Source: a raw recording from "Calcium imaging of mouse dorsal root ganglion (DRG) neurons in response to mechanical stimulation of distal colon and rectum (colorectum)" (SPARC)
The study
The authors record sensory neurons in thoracolumbar and lumbosacral DRG still connected ex vivo to the distal colon and rectum, to characterise their responses to mechanical stimuli (distension, mucosal shear) and to acidic hypertonic solution and inflammatory soup, and to map where responding neurons lie.

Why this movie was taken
It is one of many recordings made across ganglia, mice and stimuli, and was not chosen for what it shows. It films the T12 DRG of a male mouse (14.8 weeks, saline group). VGLUT2 sensory neurons express GCaMP6f (brighter when calcium rises); widefield. The file name indicates mucosal shear, fluid flow along the colorectal lining; onset times are not recorded. Only a small share of a ganglion's neurons serve the colon. Top: fluorescence as deposited, reduced in size. Bottom: same field, aligned, showing each spot's rise over baseline relative to its surroundings (black none, white 4%), lightly smoothed. The bottom panel hides field-wide changes; focus shifts, movement or debris can light it up, and rings or crescents are probably dust. 175 frames, one in 12 of 2100, over about 35 s (timing inferred from this mouse's other recordings); brief events may be missed. Scale not recorded.

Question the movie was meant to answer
Does calcium change in any neurons of this ganglion during the recording, and if so, where and when?

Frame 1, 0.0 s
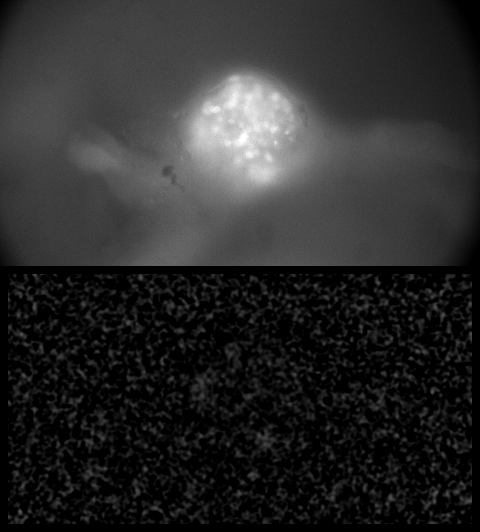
The T12 ganglion houses the cell bodies of sensory neurons, each with one axon branch to the periphery and another to the spinal cord. Colonic afferents at this level are known to travel mainly through the splanchnic nerves. Fluid shear along the mucosa would be expected to open mechanically gated channels in their endings, directly or through signals from the epithelium. Resulting spikes that reach or invade the soma open voltage-gated calcium channels, and GCaMP6f reports the calcium entry as a fast brightening that fades over roughly a second or less after a short burst, longer during sustained firing. Because few T12 neurons serve the colon, a real response should be confined to one or a few somata.

The ganglion now appears to be at rest. Many rounded somata already glow within it, while the attached nerve or root trunks are dimmer. That standing brightness mixes indicator expression, resting calcium and depth in the tissue, so a bright cell is not necessarily a firing one. The rise over baseline is weak and grainy across the field, with only faint, diffuse patches over the ganglion and no distinct soma-sized signal. No neuron can yet be called active, and whether shear has begun is unknown.

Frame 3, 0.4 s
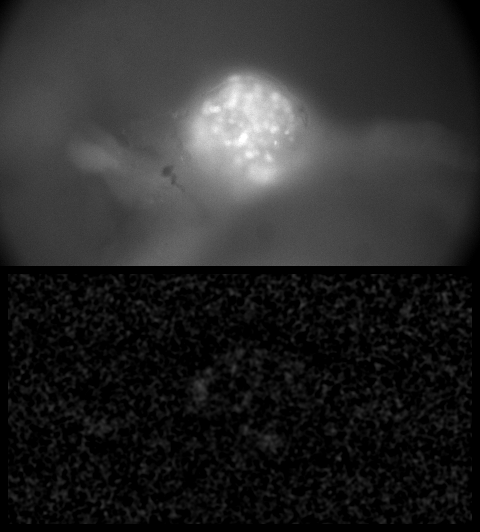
The ganglion still looks quiet: no soma shows the abrupt rise that a burst of spikes would produce. The faint elevations seen at the start persist along one flank of the ganglion and near its opposite lower edge, and they stand out slightly better only because the surrounding grain has weakened. A similar weak patch lies by the nerve or root stump on that flank's side, where few or no cell bodies are expected.

These patches are broad and blurred, and they neither climb nor decay clearly over 0.4 s, so they do not behave like calcium entering a single neuron. They more likely reflect slow baseline drift, such as early bleaching of the indicator or a slight change in focus. Slow calcium change in cells below the focal plane cannot be excluded. Silence this brief says little about whether these neurons respond to shear, since flow may not have begun.

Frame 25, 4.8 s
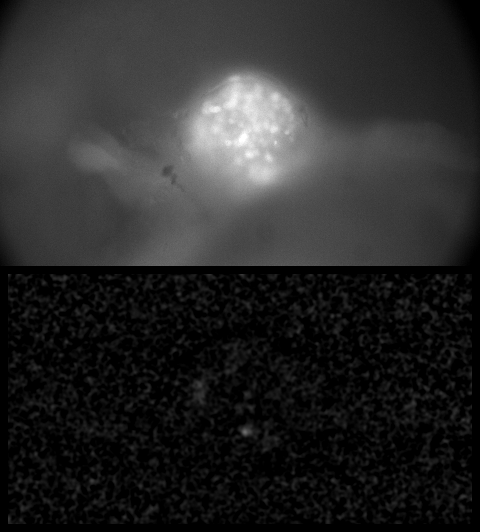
One neuron near the lower edge of the ganglion has probably fired, the first convincing activity in this recording. Its soma-sized spot emerges at about 0.6 s, holds near 1% over baseline, then climbs again from 1.6 s to a peak of 2 to 3% at about 2.4 s. It stays bright with slight waning and recovery until about 4.4 s and is weaker by 4.8 s. Neighbouring bright somata do not rise with it and the attached trunk is still, which argues against a focus shift or tissue movement.

A single spike would give one quick rise and fade. A small step, a larger climb and a plateau of about two seconds suit a burst that intensified and then continued, with calcium entry outpacing pumps and mitochondria. In intact mouse DRG, GCaMP6f separates spikes up to about 4 Hz and merges them into a raised level at 8 Hz (PMC6513768), so a smooth plateau suggests firing faster than that, although the sparse sampling here would also blur single spikes. The small amplitude may reflect out-of-focus light diluting the signal.

Shear in the colon could drive this cell, but spontaneous firing is equally possible without an onset time. The broad patches along the ganglion's flank barely change, still consistent with drift.

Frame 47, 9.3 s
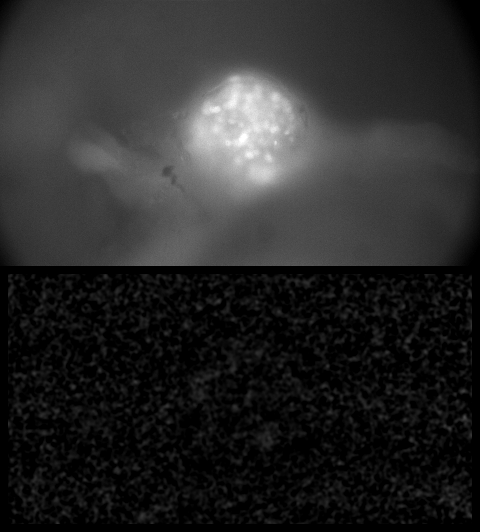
The neuron near the lower edge of the ganglion has returned to baseline, and the attached nerve or root trunk has begun to swing. The soma's calcium falls from about 4.4 s to roughly 40% of its peak by 5.6 s, holds there until about 7.0 s, drops to the grain over the next half second or so and is absent at 9.3 s. This recovery supports a real calcium event over a lasting shift in focus. The pause in the decline suggests that a little firing continued before pumps in the plasma membrane and endoplasmic reticulum, along with mitochondria, cleared the rest.

The trunk, still until about 5 s, moves back and forth from about 5.5 to 6 s, with its largest outward excursion at 6.4 s, about 2% of the ganglion's width. Flow starting in the colon, a pump or bath motion could shake it. The neuron fired and began to recover before the trunk moved, so if the swinging marks flow, flow did not start this burst.

No other soma shows a convincing rise. The broad patches on the flank and lower edge persist and weaken slightly by 9.3 s without a soma-like time course, as expected of baseline drift.

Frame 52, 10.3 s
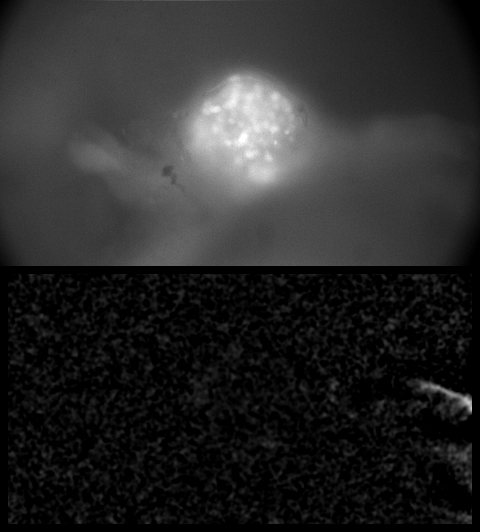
The nerve or root trunk is still swinging beside the ganglion and has just made one of its largest excursions, while the neurons stay quiet. At 10.3 s its upper margin shifts outward, as far as at 6.4 s, lighting a streak along that margin with a weaker patch below and darkened tissue between them. Paired gains and losses along an edge fit tissue moving across the background; spikes travelling through axons should instead raise calcium within the trunk, without favouring its border.

The movement has recurred since about 5.5 to 6 s, roughly once a second or faster, which suits pulsing fluid, a pump or bath motion better than a slow contraction of colonic smooth muscle. It might mark flow in the colon, but nothing in the frames identifies its source.

The ganglion holds its position to within about a tenth of a percent of its width and no soma brightens distinctly, so the tugging has not yet produced visible firing. The broad patches over the ganglion have nearly faded, further support for baseline drift.

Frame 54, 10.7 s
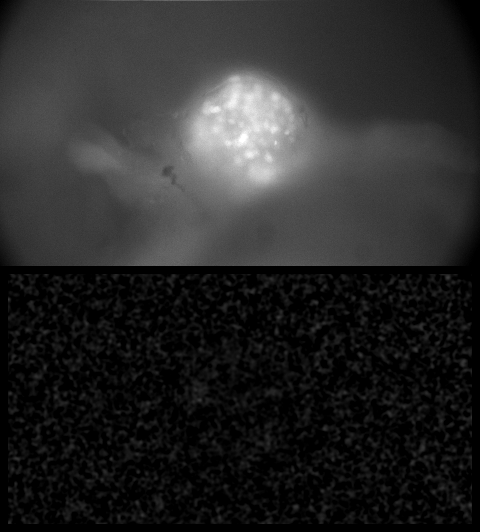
The nerve or root trunk has sprung back from its large outward excursion and overshot slightly, and the neurons in the ganglion have stayed quiet throughout. The streak along its distal upper margin has gone by 10.7 s, together with the patch below and the darkened band between them, while the margin itself lies a little inward of its resting line at 10.5 to 10.7 s. Gains and losses cancelling together support elastic recoil and argue further against calcium rising in axons.

The outward excursion lasted no more than about 0.4 s. Intestinal smooth muscle usually shortens and relaxes over seconds, so a colonic contraction is an unlikely source. Pulses of flow, the tubing or the bath fit better, though none can be identified here.

A tug that set off a burst of spikes should leave a soma-sized glow at about this time. None rises above the grain, so the movement evoked no detectable somatic calcium response; a few spikes or deeper cells could be missed.

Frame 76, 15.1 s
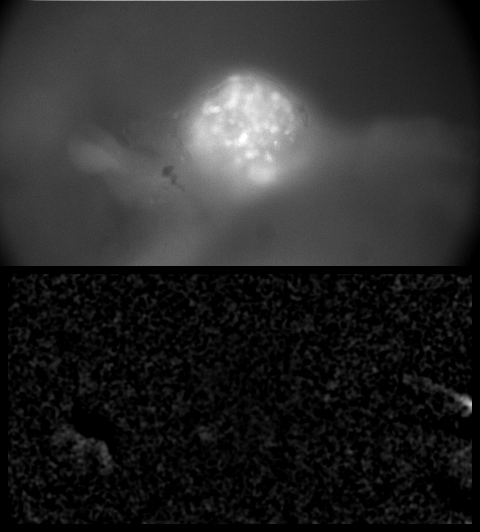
The trunk keeps swinging, material drifts past the stump on the other side of the ganglion, and the neurons show no convincing calcium rise. The trunk does not pause in this interval: its margin swings outward at 12.5 s, inward at 13.1 to 13.5 s and strongly outward again at 15.1 s, when its upper border is lit beside a darkened band. Movement recurring about once a second or faster for some ten seconds points to a continuing source such as pulsed flow, a pump or bath motion.

From about 14.5 s a light patch with a dark partner appears by the stump and moves along it. The stump's own outline shifts far less than the trunk does, and the patch is already there before the trunk's excursion at 15.1 s. Something loose and out of focus passing the stump fits better than the whole preparation tilting, and neither behaves like a neuron, in which calcium would rise in place.

A faint patch on the ganglion's lower flank, facing the stump, barely exceeds the grain at 15.1 s, so I would not call it firing.

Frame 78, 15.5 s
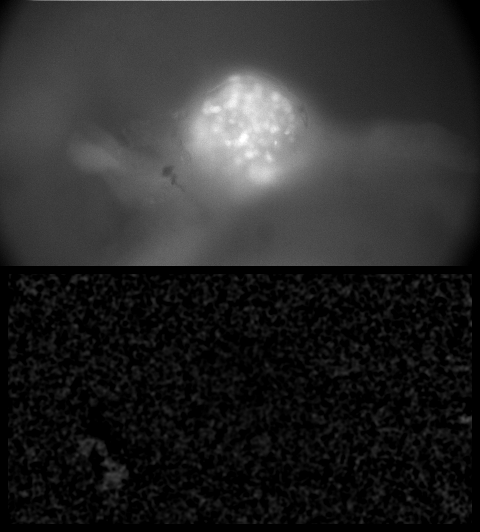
The trunk has sprung back from its excursion at 15.1 s and swung slightly inward, while the patch by the stump travels on and no neuron shows a convincing calcium rise. The lit streak on the trunk's upper margin has shrunk to its distal tip by 15.3 s and is nearly gone by 15.5 s, along with the darkened band below it. This fast recovery again fits elastic tissue released from a brief push or pull.

The patch moves away from the stump by roughly a fifth of the ganglion's width in 0.4 s, whereas the stump's outline stays in place. Out-of-focus material carried by the bath, or loose tissue flapping there, explains this better than movement of the stump itself. Fluid is therefore probably moving around the ganglion, whether or not it is moving in the colon.

The faint patch on the ganglion's lower flank is lost in the grain by 15.3 s. GCaMP6f usually decays more slowly after a burst, so that patch was probably noise or movement.

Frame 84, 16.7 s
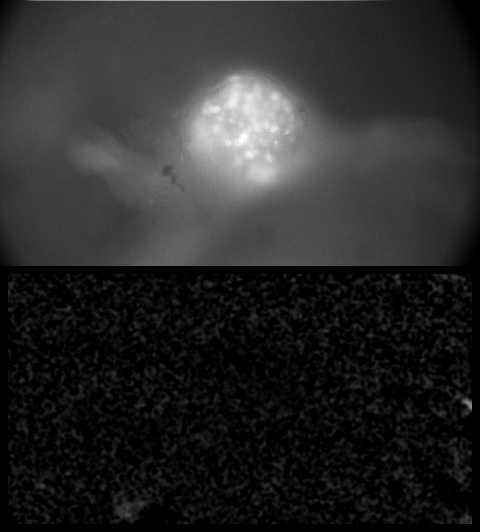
The neurons stay quiet while material drifts beyond the stump. No soma in the ganglion rises above the grain, including the one near the lower edge that fired earlier, so the continuing movement still evokes no detectable calcium entry.

The lit patch by the stump does not settle. It condenses, drifts steadily past the stump's lower margin, is brightest at about 16.1 to 16.3 s, and by 16.7 s is weaker and farther out, with darkening beside it. Calcium in a neuron would rise and fall in place, so this is most likely out-of-focus material carried by the bath, though loose tissue shifting there remains possible.

The trunk goes on swinging and makes another clear outward excursion at 16.7 s, when its distal tip shows the small streak and weak patch below. The somata stay dark through many such swings, which suggests that tugging on the trunk is a poor stimulus for them, or that the axons being moved are not those of cells in focus.

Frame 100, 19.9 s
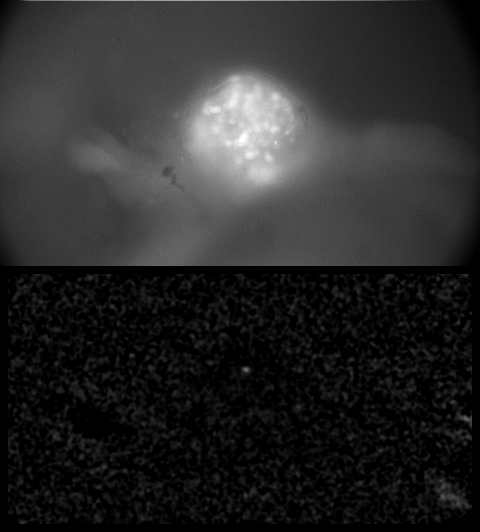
A second neuron, in the upper-central part of the ganglion and well away from the one that fired earlier, has probably become active. Its soma-sized spot is absent at 17.5 s, faint at about 17.9 s, clear by 18.9 s and still lit at 19.9 s, staying in place while neighbouring somata remain dark. Calcium that stays up for at least a second suits a run of spikes, with entry keeping pace with pumps and mitochondria, better than a single spike. The rise is only 2 to 3%, so firing may be modest or diluted by out-of-focus light.

Movement is unlikely to create this signal: the trunk swings back and forth throughout, outward at 19.3 s and inward at 19.9 s, without the spot following it, and the ganglion itself hardly shifts. The trunk had been swinging for about twelve seconds before this cell lit, so no single tug is an obvious trigger. Shear remains possible, perhaps through a slow or delayed response, as does spontaneous firing.

The drifting patch beyond the stump has gone by 17.3 s, as carried material would. Darkening over the stump at 19.9 s probably reflects renewed movement of material there.

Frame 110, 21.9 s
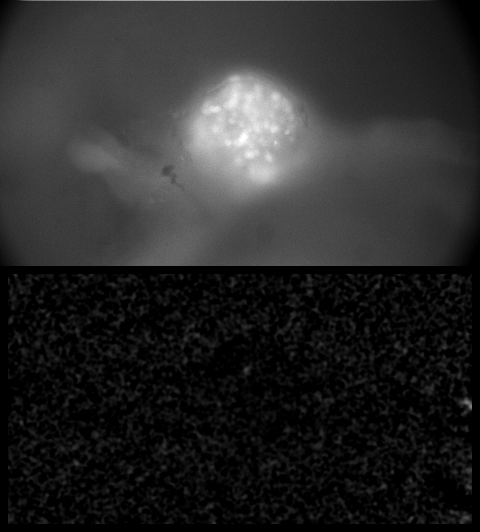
The second neuron is now recovering from its calcium transient. Its soma-sized spot stays in place and lit until about 20.9 s, weakens by 21.3 to 21.5 s, and is only faint at 21.9 s, while no neighbouring soma joins it. Calcium therefore stayed raised for about two seconds before falling over roughly one. That probably means repeated firing slowed or stopped, letting pumps and mitochondria clear calcium faster than it entered. The slow rise, plateau and fall resemble the first neuron's event, but the two were separated by well over ten seconds, so nothing here suggests a shared trigger.

The trunk jolts again at 20.3 s and has largely recoiled by 20.5 s without visibly changing the spot, which strengthens the case that the signal is calcium and not movement. The darkening over the stump also clears. A diffuse patch beyond the ganglion's lower side appears at 21.3 to 21.5 s and has gone by 21.9 s, more like passing material or shifting tissue than a neuron.

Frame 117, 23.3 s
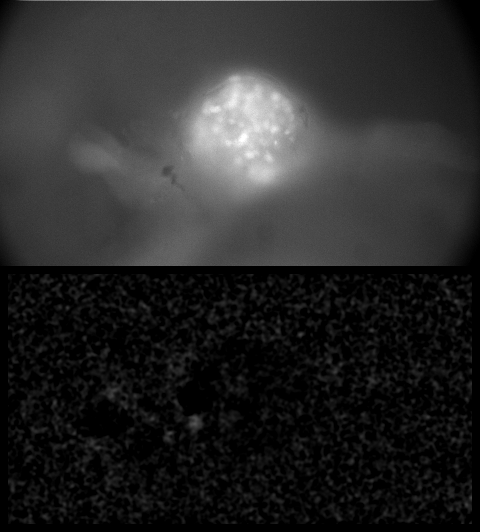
The second neuron has finished its transient, and another site at the ganglion's lower flank may be starting to fire while the tissue moves. The second soma's spot is barely visible at 22.1 s and lost in the grain by about 22.5 to 23.1 s, so calcium clearance, probably by pumps and mitochondria, has outlasted any remaining entry.

From 22.7 to 22.9 s a compact patch grows at the ganglion's lower flank, facing the stump, and reaches about 1% over its surroundings by 23.3 s. At the same time the whole ganglion dims by less than 1%, its near flank darkens locally, and the dark debris by the stump shifts slightly, so tissue or focus is changing too. The trunk also makes a large inward swing at 22.5 s. Calcium entering a neuron and a movement effect are both possible; a calcium rise would have to persist once the tissue settles.

A brief spot at the trunk's base at 22.9 s is gone by 23.1 s, too short-lived to count as firing.

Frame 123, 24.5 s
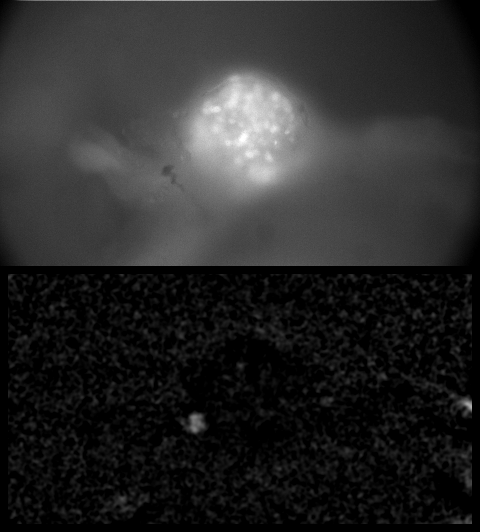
A neuron at the ganglion's lower flank, facing the stump, is probably firing. The compact patch first seen at 22.7 to 22.9 s stays in place and strengthens to 2 to 2.5% by 24.5 s, while the loss beside it shrinks and has largely gone by 24.1 s. It passes the test I set at 23.3 s, so I favour calcium entry over tissue movement. A climb lasting more than a second suits repeated spikes loading calcium faster than pumps and mitochondria remove it. No sharp soma stands out there in the standing fluorescence, so the cell may be dim at rest or out of focus.

The trunk swings outward strongly at 24.5 s. The neuron's rise began well over a second earlier, so this swing did not trigger it, though the earlier movement could have.

A faint spot also appears in the upper-central ganglion from about 24.1 s. It lies beside the second neuron's position, more than one spot's width away, so it is not that cell firing again. It arises while the ganglion is slightly out of focus, so a weak response in a neighbouring neuron is possible but not secure.

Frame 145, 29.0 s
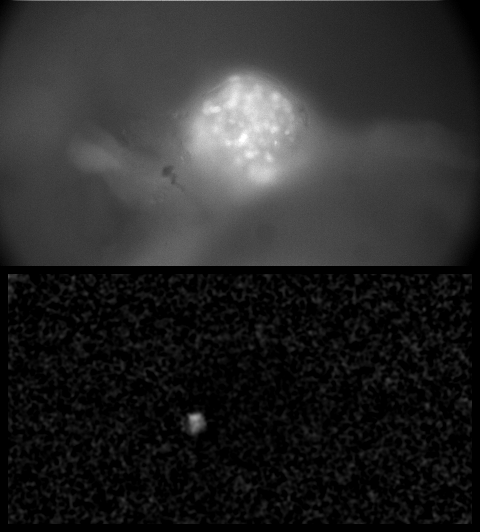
The neuron at the ganglion's lower flank probably keeps firing, since its patch stays in place and rises from about 2.3% at 24.5 s to a plateau of about 2.8% from 26 s onward. The trunk goes on swinging until about 27 s and is then still, and the ganglion's sharpness partly recovers from its dip at 24 s, yet the patch does not change with either, so movement is not sustaining it. Calcium raised for about six seconds, longer than in the first two neurons, would need continued entry to balance pumps and mitochondria, as in a slowly adapting afferent or ongoing spontaneous activity.

Some doubt remains, because the patch arose as tissue and debris near the stump shifted. A shift of the smoothly shaded tissue there should leave a thin edge of paired gain and loss, however, and the patch is a filled disc, within the range of the ganglion's bright bodies though larger than the other active spots. A bright particle settling there cannot be excluded.

The faint upper-central spot beside the second neuron's position is clearest at about 25 to 26 s and fades slowly into the grain by about 29 s. A weak burst in a separate, neighbouring neuron would explain it, with focus drift as the alternative.

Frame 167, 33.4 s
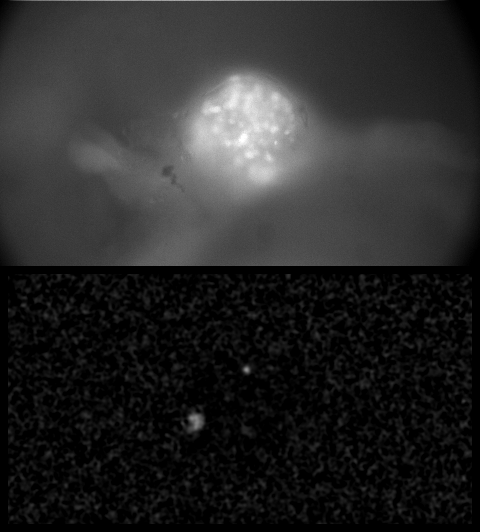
Two neurons have probably fired in close succession while the tissue is still. The neuron near the lower edge brightens from about 31.0 s, is clearest at about 32.2 to 32.4 s at half or less of its first rise, and is fading by 33.4 s, which suits a shorter burst followed by calcium clearance. The upper-central neuron is dark until about 32.0 s, appears by 32.2 to 32.4 s, dips slightly and then climbs to 3% or more at 33.4 s, so calcium is still rising there. Each spot lies within a fraction of a soma's width of where the first and second neurons fired, so these are very probably the same cells firing again.

Their near coincidence could reflect a common drive, but chance overlap of spontaneous bursts explains it as well. The trunk has been still since about 27 s, so if its swinging marked flow, both bursts came after flow had stopped.

The patch on the lower flank has now lasted more than ten seconds and has sunk slightly, from about 2.8% to 2.5%, with no movement to account for it. The dark gap along one side lies where a thin strand already crosses the ganglion's edge, so it need not mean debris. Sustained calcium in a neuron remains the better explanation, short of certain.

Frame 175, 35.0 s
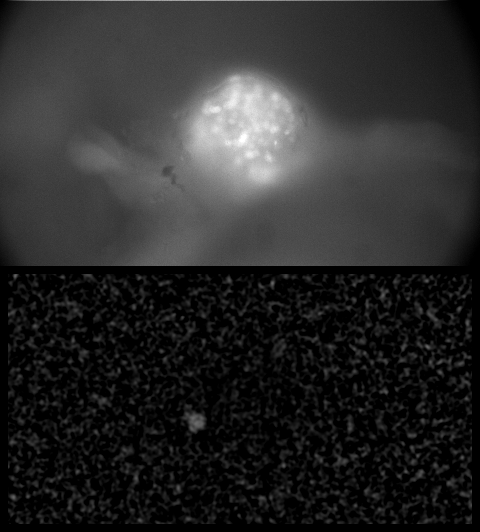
The upper-central neuron is recovering from a second transient as the recording ends, and no new soma has become active. Its spot is brightest at about 33.6 s, has fallen to about half by 34.4 s and is still slightly above the grain at 35.0 s, so calcium clearance is unfinished. This peak was briefer than the plateau at 18.9 to 20.9 s but at least as high, so the spike burst was probably shorter and no weaker, with pumps and mitochondria then clearing calcium over a similar second or two. The neuron near the lower edge has returned to baseline.

The patch on the lower flank persists to the end but is about a fifth below its highest level. A slow decline in place with still tissue is what waning calcium would give, and is harder to explain by displaced tissue, though bleaching or slow drift of a particle could mimic it.

Calcium therefore changed at two sites, near the lower edge and in the upper-central ganglion, each more than once, and probably at a third on the lower flank. Such sparse bursts could be colonic afferents responding to shear or spontaneous activity. The bursts at the first two sites do not line up with the period when the trunk was swinging, which gives no support to a simple response to flow.

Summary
The T12 ganglion holds sensory neurons whose spikes open voltage-gated calcium channels in the soma; GCaMP6f reports the entry, and pumps and mitochondria then clear it. Most neurons stayed quiet for 35 s. A neuron near the lower edge rose in two steps from about 0.6 s, was bright from 2.0 to 4.4 s and was back in the grain soon after 7 s. A second, in the upper-central ganglion, rose from about 17.9 s, held until about 20.9 s and recovered by about 23 s. Both fired again late, at about 31.0 to 34 s and from 32.2 s to the end. These small rises, 2 to 4%, suit short trains of spikes. A third site, on the lower flank, rose from 22.7 s, held at nearly 3% and had sunk by about a fifth at the end; sustained calcium in a neuron is the likelier reading. A faint spot beside the second neuron from 24.1 to about 29 s may be a fourth cell. The nerve or root trunk swung continually from about 5.5 to 27 s, and material drifted past the stump, without evoking time-locked calcium.

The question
Largely answered. Calcium changed in two neurons: near the lower edge (peaks at 2.4 s and about 32.3 s) and in the upper-central ganglion (18.9 to 20.9 s, and 33.6 s). Rise and decay in place, repetition at the same spot and dark neighbours support this. The lower-flank patch (22.7 to 35.0 s) is probably a third neuron: a shift of the surrounding tissue predicts neither its sign nor its filled shape, and in a sacral ganglion of the same dataset in-focus somata show similarly slow, lasting rises. It arose during movement, so doubt remains. The streaks at 10.3 s and the drifting patch at 16.7 s are movement. Without onset times, the movie cannot show whether shear drove any neuron, and brief or deep events could be missed.

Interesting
1. The trunk began to swing at about 5.5 s and stopped at about 27 s. This may mark the flow, but another shear recording of this same ganglion shows only scattered jolts, and a distension recording also shows a bout of movement, so it is not a dependable clock. If it does mark flow, the first neuron fired before it and both late bursts came after it, which favours spontaneous activity; the second neuron's first burst and the flank rise fell within it. I am sure of the movement but not its cause. Logging flow and filming the colon would test it.

2. None of these sites responded in that other shear recording of the same ganglion and focal plane. That weakens a reliable shear response, though afferents may fatigue or flow may have differed. Several repeats per stimulus, interleaved with no-flow trials, would separate evoked from spontaneous firing.

3. The lower-flank site stayed raised for over ten seconds where the other two recovered within a few. It could be a slowly adapting or tonically firing neuron, an injured cell whose calcium regulation is failing, or a settled particle; I lean toward a neuron. Calcium-insensitive co-imaging, focal stacks, and testing whether tetrodotoxin or lidocaine abolishes it would help decide.

